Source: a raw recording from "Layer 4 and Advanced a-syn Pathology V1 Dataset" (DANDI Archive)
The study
The authors injected alpha-synuclein preformed fibrils, which seed Lewy-like aggregates, into mouse primary visual cortex (V1) and imaged neuronal calcium there in living mice: layer 4 at 3-6 months after injection, and other mice at a later stage.

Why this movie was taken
It is one of many runs, spontaneous or visually stimulated, collected to follow V1 activity. Live Scnn1a-Cre:GCaMP8s mouse 1238, 3 months after injection; the file does not say whether it got fibrils or was a control. The run is labelled DG, read as drifting gratings; stimulus times are not stored. Two-photon imaging of GCaMP8s, mainly in layer 4 excitatory neurons; it brightens when they fire and does not label aggregates. Left: fluorescence. Right: same field, dF/F against each pixel's 30th percentile in this clip, 0% (black) to +60% (white); speckle is noise, embossed edges are motion. Raw frames 100-699 of 1500 at 10 Hz, 4 averaged per frame (0.4 s), 0 to 59.6 s; brief events are blurred. Rigidly aligned, smoothed, fixed contrast; bleaching not corrected. Depth and scale not given; the picture may be rotated or mirrored.

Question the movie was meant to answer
Which neurons, if any, change in calcium signal during the visual stimulation run, when, and how are these changes distributed across the field?

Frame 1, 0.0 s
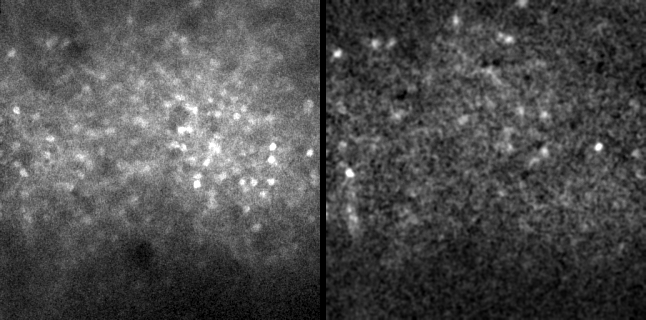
Layer 4 excitatory neurons of mouse V1 form the main input stage of this cortex: they take visual drive from the thalamus, combine it with recurrent excitation and local inhibition, and pass it to other layers. When one fires, calcium enters through voltage-gated channels and GCaMP8s brightens, then dims over roughly a second or less as calcium is cleared. In mouse V1 generally, neurons preferring different orientations are largely intermingled, with only weak clustering (PMC4974656, PMC5078743), so a grating should recruit scattered cells rather than a patch. The run probes that recruitment; seeded alpha-synuclein could alter it, but this animal's treatment is unknown and aggregates are unlabelled.

At the start, the surrounding neuropil is already raised, about 17% above its baseline, while only a few somata stand out from it. Most bright somata in the central band rise no more than the haze around them, so their brightness mainly reflects resting calcium or indicator level. Two somata clearly exceed their surroundings, one toward each side of the band, with several weaker ones scattered, mostly above it. The elongated signal beneath one active soma could be its dendrite, though another process or slight motion is possible. The round dark gaps are probably vessels. Without stimulus times, this activity could be evoked or spontaneous.

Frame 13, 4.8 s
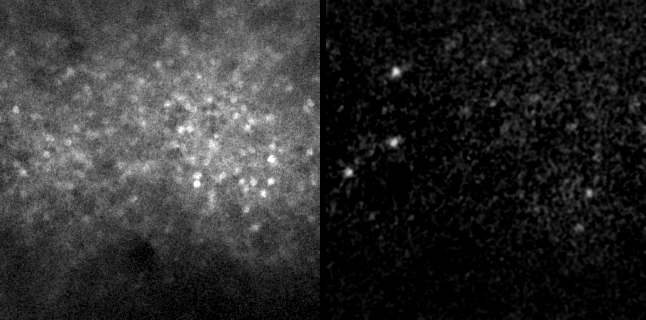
The active set of layer 4 neurons turns over within seconds, while a few cells keep their calcium high. The right-hand soma active at the start stays bright to about 1.6 s, then dims to near baseline by 3.2 s, suggesting its firing slowed and calcium was cleared. By 1.6 s, two more somata on the left and one at the lower right have brightened. The original left-hand soma also brightens again at 1.6 s, and all three left-hand cells stay elevated to 4.8 s, probably through repeated firing, since GCaMP8s would otherwise decay sooner. The streak beneath the original soma fades by 1.6 s while that soma is bright, which makes my dendrite reading less likely.

The responders are scattered among quiet neighbours, as expected for intermingled tuning, but spontaneous firing could look the same. The diffuse signal is high throughout the first 4 s, with peaks at 2.0 and 3.2 s, then falls sharply by 4.8 s across the whole field. Quieter neuropil is the simplest cause: the tissue is blurred by motion at 3.2–4.0 s, but the haze was just as strong in the sharper images at the start, and it keeps falling after the image sharpens at 4.4 s.

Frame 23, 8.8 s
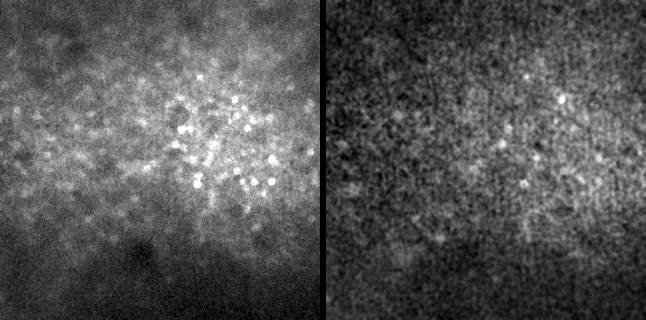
The layer 4 network first falls nearly silent, then brightens almost everywhere within 0.8 s. The three active left-hand somata fade at slightly different times: the lowest is already weak by 5.6 s but lingers to 6.8 s, the upper drops by 6.8 s, and the middle one by 7.2 s. A small, brief rise in the diffuse signal at 6.4 s interrupts this decline. The staggered losses suggest each cell's firing stopped at its own time. One right-hand soma brightens at 7.6 s and is already dimming at 8.0 s, when nearly everything else lies at baseline.

By 8.8 s the diffuse signal has risen across the field, most strongly on the right, where several scattered somata stand out above it. Shared thalamic and recurrent drive, raising calcium in many dendrites and axons at once, could produce this, triggered by a grating or by a change in arousal. The tissue keeps its sharp detail through the rise, which argues against a focus shift as the main cause. A dark spot in dF/F marks a central soma that stays quiet while the neuropil around it brightens.

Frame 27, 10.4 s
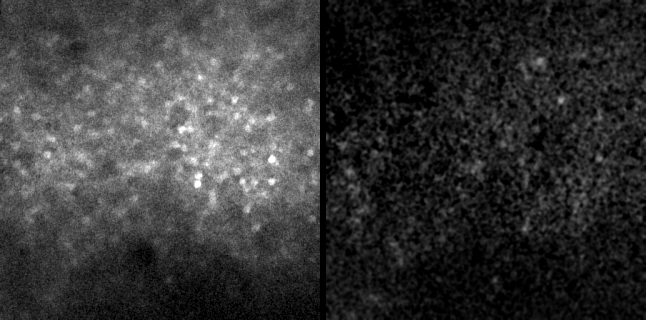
The layer 4 network settles back toward quiet after a field-wide rise lasting about 1.6 s. The diffuse signal dips at 9.2 s, recovers at 9.6 s, then falls to about a third of its peak by 10.4 s, so the rise was brief and uneven. One upper-right soma behaves differently: it stays well above its surroundings through 9.6 s, weakens at 10.0 s and is faint by 10.4 s. That persistence suggests repeated firing, then calcium clearance. The lower cell of a bright pair below the centre is also raised during the rise and fades with it. A softer patch above the upper-right soma appears at 9.6 s and fades more slowly than the field, perhaps neuropil or an out-of-focus cell.

Most other right-hand somata flicker between frames, so I would not count them as separate responses. The dark dF/F spot persists on one central soma, which therefore looks quiet against the brighter neuropil rather than displaced. Cell outlines stay as sharp at the height of the rise as after it, so a shared burst of input to dendrites and axons, visual or arousal-related, explains it better than a focus change.

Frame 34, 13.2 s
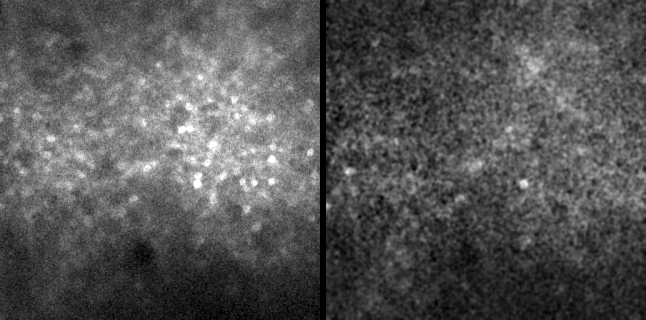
The layer 4 network dips to a quiet state at about 11.2 s, with the persistent upper-right soma now near its surroundings, then the diffuse signal returns, first on the right at 11.6 s and then across the field. This second rise is strongest at 13.2 s. Against it, the lower cell of the bright pair below the centre, already among the brightest at rest, starts to brighten at 12.8 s and stands out clearly at 13.2 s. A left-hand soma also climbs over those two frames. These two are the best candidates for new firing, again far apart among quieter neighbours.

The soft upper-right patch reappears with the field-wide rise, so it is more likely neuropil or out-of-focus cells than one neuron. The central soma is indistinct and dark in dF/F at 11.6–12.0 s, but is plainly visible in fluorescence by 13.2 s. The bright cells around it keep their shape, so it probably begins to raise its own calcium rather than moving into focus. Shared input is the likelier source of the diffuse rise. The recurrence alone cannot show grating timing.

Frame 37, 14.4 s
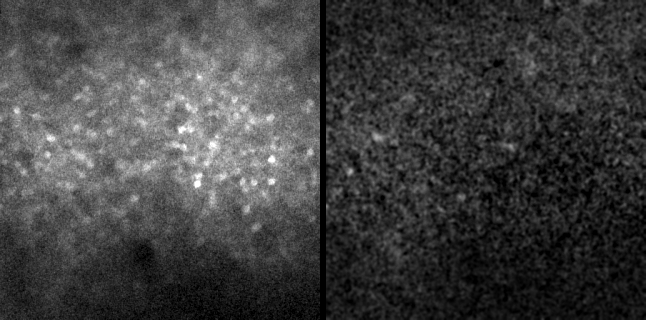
The second field-wide rise ends as the layer 4 network returns toward quiet. The diffuse signal stays raised through 14.0 s, then falls sharply by 14.4 s, lowest across the right and lower field, so this episode lasted roughly 2.5 s, somewhat longer than the first. The soft upper-right patch fades with it, again as expected for neuropil or out-of-focus cells.

The lower cell of the bright pair follows its own course: it remains strong at 13.6 s, then drops into the background by 14.0 s while the diffuse signal is still high. Its firing probably stopped, allowing calcium clearance. The left-hand soma fades by 14.0 s but still stands out at 14.4 s, perhaps through renewed or continuing firing. Another left-hand soma and a small central spot are visible at 14.4 s, but one frame is weak evidence for new responses. A dark dF/F spot high in the field lies on a soma, so that cell looks quiet against raised neuropil rather than shifted.

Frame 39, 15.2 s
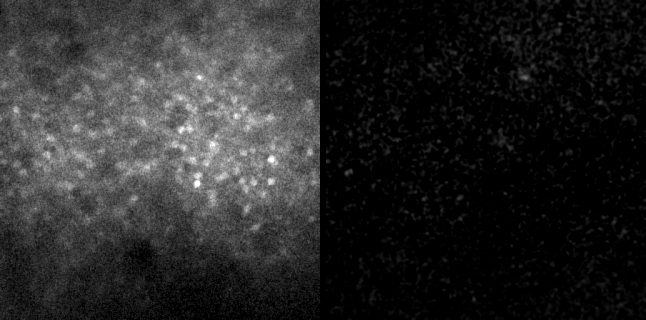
The layer 4 network continues into a near-silent state, with the diffuse signal falling to or below baseline on the right by 14.8 s and across most of the left by 15.2 s. Calcium clearing from dendrites and axons as shared input wanes would explain a widespread decline. The right-to-left lag may instead reflect uneven focus change, so I would not read it as activity travelling across V1.

The scattered somata fade at different times. The upper of the two left-hand somata loses its contrast by 14.8 s, while the lower stays faintly above its surroundings through 15.2 s, probably from residual calcium or weak continued firing. The small central spot also persists at 14.8 s, making it a better candidate for a brief response than I first judged, then blurs to a faint patch by 15.2 s. No new soma responds convincingly. Many resting somata remain bright in raw fluorescence, again showing that brightness alone does not mean firing.

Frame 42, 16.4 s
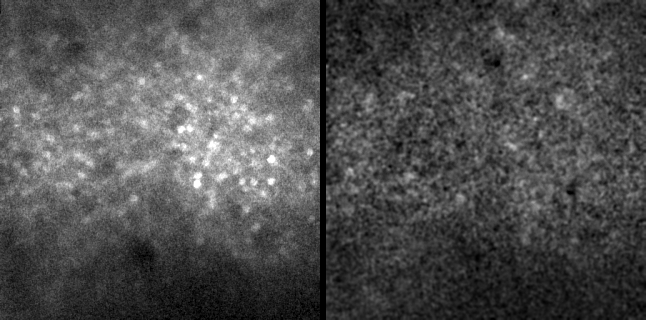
The layer 4 network stays almost silent through 16.0 s, apart from one soma high in the band, right of centre, then brightens almost everywhere within 0.4 s. That soma is faintly raised at 15.2 s, peaks as a compact spot at 15.6 s and is weaker by 16.0 s. A short burst of firing followed by calcium clearance fits this well, because its neighbours were quiet at the time.

At 16.4 s the diffuse signal rises for a third time, nearly 5 s after the second rise began. Shared visual or arousal-related drive to dendrites and axons could do this. The pattern of cells is not blurred or displaced as the haze appears, so brain movement is unlikely to be the main cause. A dark dF/F spot high in the field again falls on a soma that is quiet while the neuropil around it brightens. A broad patch right of the active soma is faintly visible at 16.0 s, before the rise, perhaps local neuropil or an out-of-focus cell.

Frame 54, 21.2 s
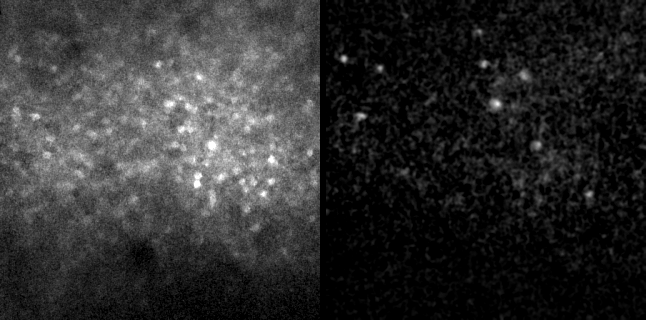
The layer 4 network recruits its clearest group of active neurons so far, then keeps several active as the diffuse signal fades. At 16.8–18.0 s a few well-separated somata brighten briefly, including an upper left-hand one and another near the top. One central-upper soma is weak at 18.0 s, peaks at 18.4–18.8 s and is gone by 19.6 s, as expected for a short burst. By 19.6 s at least five separated somata, two far on the left and three in the upper centre, have brightened nearly together. Most remain raised at 21.2 s, along with a lower-right soma active since 18.8 s. The tissue is blurred by motion from about 18.8 to 20.4 s, so exact onsets are uncertain, but these cells stay bright once the image is sharp again, which supports repeated firing.

The diffuse signal falls on the left by 19.6 s, lingers on the right to 20.8 s, then drops to near baseline. Grouped activity across distant cells could reflect a shared preferred grating, although spontaneous ensembles look similar. A left-hand and a central soma also stand out by 21.2 s. The central one was indistinct in the first 12 s and is now among the brightest in the field, so it has probably raised its own calcium.

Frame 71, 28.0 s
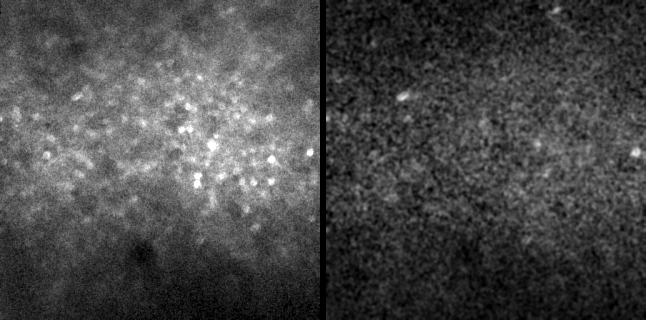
The layer 4 network closes its large ensemble, passes through near-silence, then activates a largely different set of neurons. Most of the grouped somata have faded by 22.4 s, though two in the upper centre dim more slowly, as expected when firing stops at different times. As they decline, two others stand out at 22.4 s: a far-left soma beside one active earlier, and the upper cell of the bright pair below the centre. Both are faint by 23.6 s and at baseline by 24.8 s, so each probably fired a short burst.

A field-wide rise begins at 25.2 s, about 9 s after the last strong one began, and is back near baseline by 27.2 s; a separate rise follows at 28.0 s. The very bright central soma climbs above its surroundings at 25.6–26.4 s and stays raised when the haze falls, making real firing more likely. By 28.0 s, a soma left of centre, faint at 27.2 s, and another at the right edge brighten strongly in fluorescence and dF/F. The left-hand cell is the one that fired briefly at about 17 s, so it is being re-recruited; the right-edge cell is a new, widely separated response.

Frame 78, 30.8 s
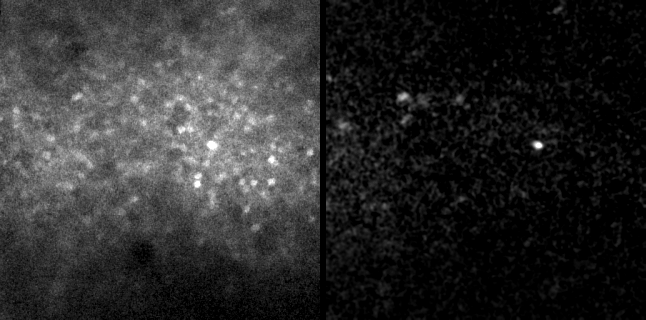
The layer 4 network now keeps two distant neurons active while other responders drop out. The very bright central soma, modest at 28.0 s, is already strong by 28.4 s, holds a plateau to 30.4 s and still stands out at 30.8 s, when its surroundings have fallen to baseline. This outlasting of the haze makes sustained or repeated firing much more likely than focus. Since the same cell was indistinct at the start of the clip, its present brightness reflects raised calcium at least as much as a high indicator level.

The left-hand soma stays high through 30.4 s and is only slightly weaker at 30.8 s. A soma just beneath it appears at 28.4 s, is clearest at 30.0 s and is faint by 30.8 s. The right-edge soma fades from 28.8 s to baseline by 30.4 s, fitting calcium clearance after a shorter burst. The central-upper soma that flashed at 18.4–18.8 s flashes again at about 30.4 s.

The diffuse signal dips, rebounds at 29.6 s, mostly on the right, then collapses by 30.8 s. These swings don't track the strongest somata, and the image stays sharp, so broad neuropil input is the likelier cause.

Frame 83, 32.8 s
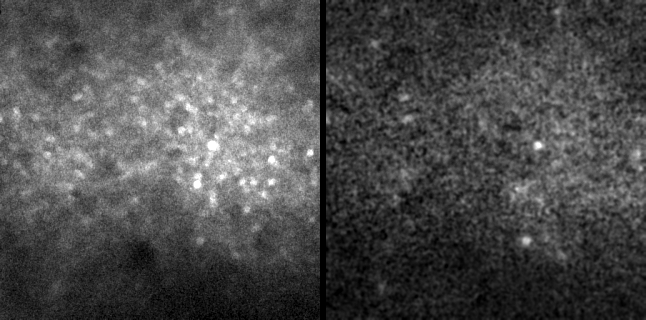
The layer 4 network sinks to near-silence by 32.0 s, then brightens broadly again while a new neuron switches on. The very bright central soma dims in steps from 30.8 to 32.0 s but stays above baseline in the quietest frame, as expected if its firing slows without fully stopping. The left-hand soma and the one beneath it fade to almost nothing by 32.0 s, probably as calcium is cleared after their bursts.

At 32.4 s, about 4 s after the previous rise, the diffuse signal climbs first around the lower right-hand cells, then across most of the field by 32.8 s. Local neuropil recruitment could start this way. The cells keep their shape as it spreads, so an uneven focus change fits less well; the dark dF/F spot near the central soma lies on a neighbouring cell that stays quiet. The central soma still exceeds its surroundings, though part of its apparent rebound may be added haze.

A soma low in the field, below the bright pair, is raised at 32.4 s and strengthens in fluorescence and dF/F by 32.8 s. It exceeds its surroundings, so firing is likely. The right-edge soma is also faintly raised, a weaker candidate.

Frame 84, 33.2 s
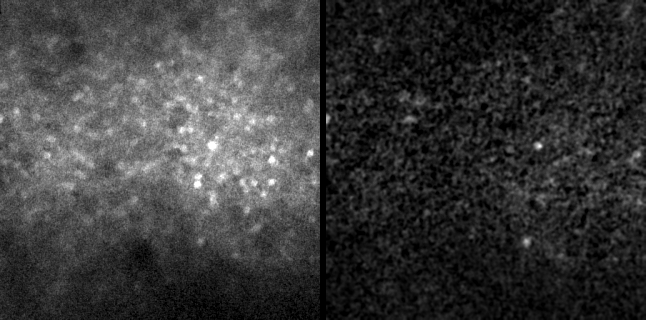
The layer 4 network is dropping out of this field-wide rise, leaving a few scattered neurons with raised calcium. The diffuse signal halves within 0.4 s across the whole field. That is fast, but within reach of calcium clearance from neuropil seen with this quick indicator, and the tissue detail does not change, so no focus shift is needed to explain it. With an onset at 32.4 s, this is one of the shorter rises.

The soma low in the field still stands out, only slightly dimmer, now that its surroundings are darker. That supports real firing rather than added haze. The very bright central soma also persists and is little changed relative to its surroundings, so its rebound at 32.8 s was partly shared signal on top of continuing activity. The right-edge soma and the left-hand pair stay faintly raised, perhaps with weak firing or residual calcium. A soma cut by the far-left border brightens in dF/F, but there a small sideways movement could mimic a response.

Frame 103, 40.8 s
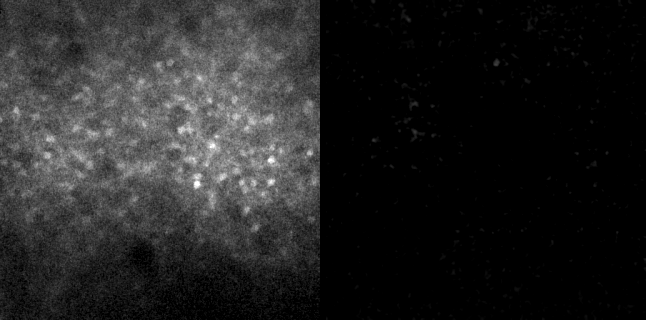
The layer 4 network falls nearly silent, brightens broadly from 36.4 s, then sinks to one of its quietest states. By 34.4 s the low soma is at baseline and the central one only faint, as expected once firing slows and calcium clears. The new rise begins about 4 s after the previous one and is strongest on the right at 36.8–37.2 s, with several left-hand somata and the right-edge soma above it. The image stays sharp, and the dark dF/F spots fall on quiet cells such as the upper one of the bright pair, so shared neuropil input is more likely than a focus shift.

The central soma brightens as the haze passes, peaking at 37.6–38.0 s, with a neighbour just below it and a few left-hand somata; short bursts are likely. A central-upper soma that flashed earlier does so again at about 38.8 s. All are near baseline by 39.6 s. By 40.8 s one upper-central soma is slightly raised, a weak candidate. The central soma is now dimmer in fluorescence than its bright lower neighbour, so its earlier brightness reflected ongoing activity rather than a fixed indicator level.

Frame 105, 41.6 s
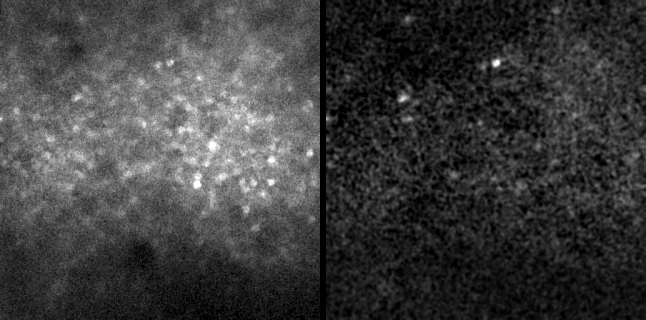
The layer 4 network leaves its quiet state as a few widely separated neurons switch on, while another field-wide rise builds. The upper-central soma, only a weak candidate at 40.8 s, changes little at 41.2 s, then brightens sharply in fluorescence and dF/F by 41.6 s. An upper left-hand soma, the cell that was active at 28–31 s, follows a similar course, faint at 41.2 s and strong at 41.6 s, so both probably began firing within about the same 0.4 s. Shared drive, visual or spontaneous, could link them. Weaker signals beneath the left-hand soma and near the top of the field also persist over both frames, and may be smaller responses.

The diffuse signal grows more gradually than in some earlier rises, starting faintly by 41.2 s. These compact somata far exceed it, so haze alone cannot explain them. The very bright central soma barely rises above its surroundings. A far-left border spot coincides with a sideways shift, so I would not count it as firing.

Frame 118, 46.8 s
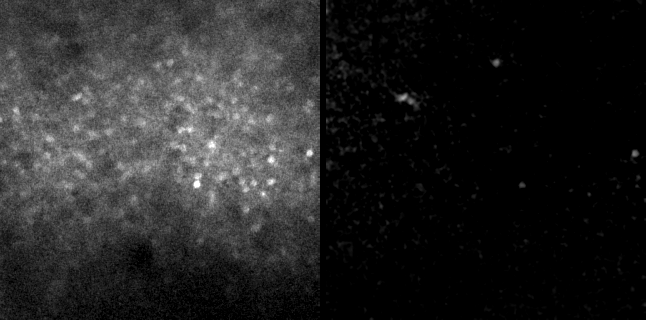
The layer 4 network keeps one neuron active through a quiet spell, then recruits a second scattered group. As the field-wide rise fades by 42.4 s, the upper-central soma stays strong to 44.0 s, then weakens but is still visible at 46.8 s. About 5 s of raised calcium implies repeated firing. Its immediate left neighbour, one of the cells grouped at 19.6 s, is high from 42.0 to 42.8 s and nearly gone by 44.0 s, fitting a shorter burst with different partners this time.

By 45.2 s, the right-edge soma and the lower cell of the bright pair have switched on, far apart. The upper left-hand soma, at baseline by 43.2 s, is strong again by 45.6 s, so it probably fired a second burst. This group overlaps another diffuse rise, which starts about 3 s after the last. Motion does distort the image around 46.0 s, but these somata still stand out at 46.8 s after the haze collapses, making real firing likely. The very bright central soma rises for about 1 s but does not outlast the haze. Repeated use of the same cells could reflect recurring gratings or spontaneous ensembles.

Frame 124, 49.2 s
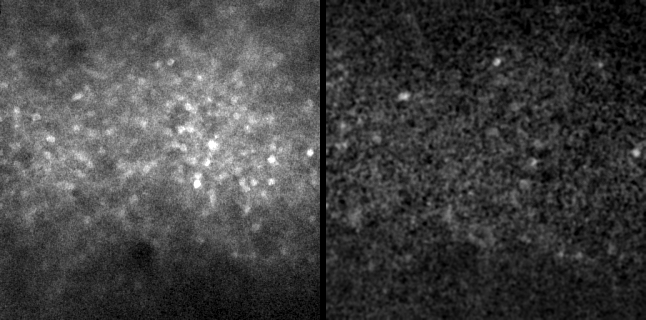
The layer 4 network sinks to near-silence, then the same scattered neurons brighten again as another field-wide rise builds, about 4 s after the last one began. By 47.6 s only the upper left-hand soma is clearly raised, while the upper-central and right-edge somata and the lower cell of the bright pair are barely detectable. Calcium clearance after their bursts fits this, with weak continued firing probably holding the left-hand cell up.

From 48.0 s the diffuse signal grows gradually, first across the lower right, and covers the field by 49.2 s. The right-edge soma leads, already strong at 48.8 s. The left-hand and upper-central somata still blend into the haze then, but stand out sharply at 49.2 s, so haze alone does not explain their jump, and renewed firing is likely. Their return together again fits shared visual or spontaneous drive.

The neighbour just below the very bright central soma also brightens, climbing since about 48.4 s while the image stays sharp, so it is probably firing too.

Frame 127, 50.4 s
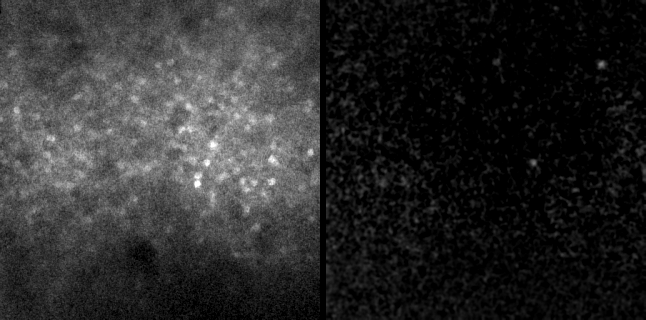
The layer 4 network falls quiet again as this field-wide rise ends after about 2 s, and the neurons that are active change over. The right-edge soma weakens at 49.6 s and is at baseline by 50.0 s. The upper left-hand soma holds to 49.6 s, is only a trace at 50.0 s and then disappears, while the upper-central soma fades more slowly and is still faint at 50.4 s. Staggered losses like these fit bursts ending at different times, followed by calcium clearance.

Two other cells outlast the haze. An upper-right soma, faint at 49.2 s, strengthens by 50.0 s and stays raised at 50.4 s while its surroundings darken, so it probably began firing as the others stopped. The neighbour just below the very bright central soma also stays compact and raised through 50.4 s, about 2 s of elevated calcium, which supports real firing. A different grating could favour this pair, but so could spontaneous turnover.

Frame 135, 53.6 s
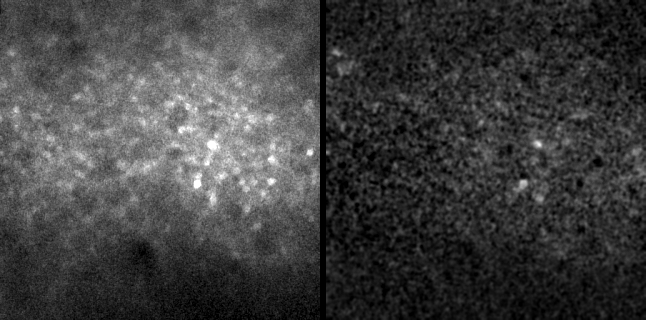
The layer 4 network passes through another near-silence, then recruits a compact group of neurons as another field-wide rise builds. The upper-right soma fades by 50.8 s and is gone by 51.6 s, as expected once firing stops and calcium clears. The neighbour below the very bright central soma drops out by 51.6 s, with only a faint return at 52.0 s. At 50.8 s, with almost everything else dark, the central-upper soma that has flashed several times before flashes once more.

The diffuse signal rises by 52.4 s with no soma clearly above it, dips, then climbs again. By 53.2 s the central soma, the lower cell of the bright pair and a soma just below that pair stand out. The first two strengthen by 53.6 s while the third weakens, so they are not simply following the haze, and firing is likely. This group is closer together than most earlier ones. An upper soma left of centre shows only at 53.2 s, and two upper-left patches strengthen by 53.6 s; these are weaker candidates. A dark dF/F spot falls on the upper cell of the pair, which therefore looks quiet beside its active neighbour.

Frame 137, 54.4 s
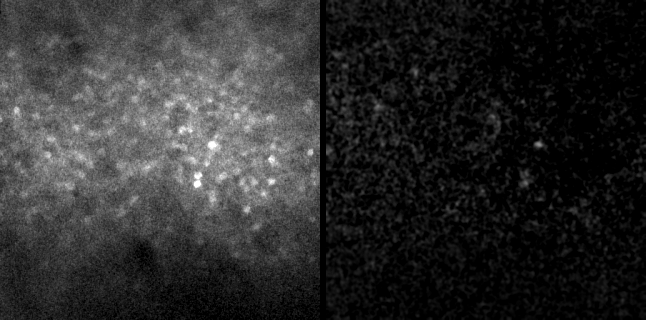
The layer 4 network loses this field-wide rise, and the compact group thins to one clearly active neuron as others begin to turn on. The diffuse signal eases by 54.0 s, then collapses by 54.4 s, most deeply on the right, so this rise lasted about 2 s, like several before it. The very bright central soma stays strong at 54.0 s and, though dimmer, still stands out from its dark surroundings at 54.4 s, which supports real firing now slowing.

The lower cell of the bright pair also holds at 54.0 s but is only a faint smear by 54.4 s, probably as calcium clears. The soma below the pair weakens into the background, and so do the upper-left patches, which therefore remain unconvincing. At 54.4 s the upper cell of the pair, dark at 53.6 s, becomes more distinct in fluorescence and edges above its surroundings in dF/F, so it may be starting to fire as its partner stops. An upper-left soma is also faintly raised. A faint arc beside a dark, vessel-like gap suggests slight tissue movement there.

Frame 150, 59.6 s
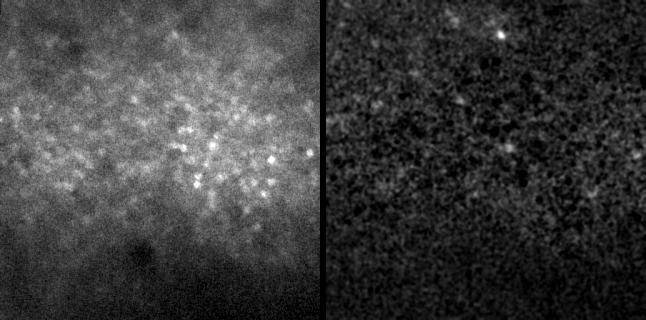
The layer 4 network spends most of this interval near silence, broken by brief field-wide rises at 55.6 and 57.6 s, then ends the clip with another and one strong response. At 54.8 s, while the field is dark, an upper-left soma and the upper cell of the bright pair flash strongly with the central soma; all three have weakened by 55.2–55.6 s, fitting short bursts and calcium clearance. A left-hand soma stays faintly raised to 56.8 s, and the upper-left cell returns at 58.4–58.8 s.

A soma near the top of the field, also active at about 17 s, is raised from 55.6 to 58.0 s, dips, then stands out sharply at 59.6 s, so a new burst is likely. A soma left of the central one is raised at 58.8 s, before the haze, and persists. Many dark spots and a loss of detail show that motion affects this last frame.

Across the clip, neurons respond as sparse, changing, mostly scattered sets with repeat members. The diffuse signal and a minority of somata share a rhythm of about 4 s, which suggests a repeating stimulus. Without stimulus times, grating tuning cannot be assigned, nor any alpha-synuclein effect.

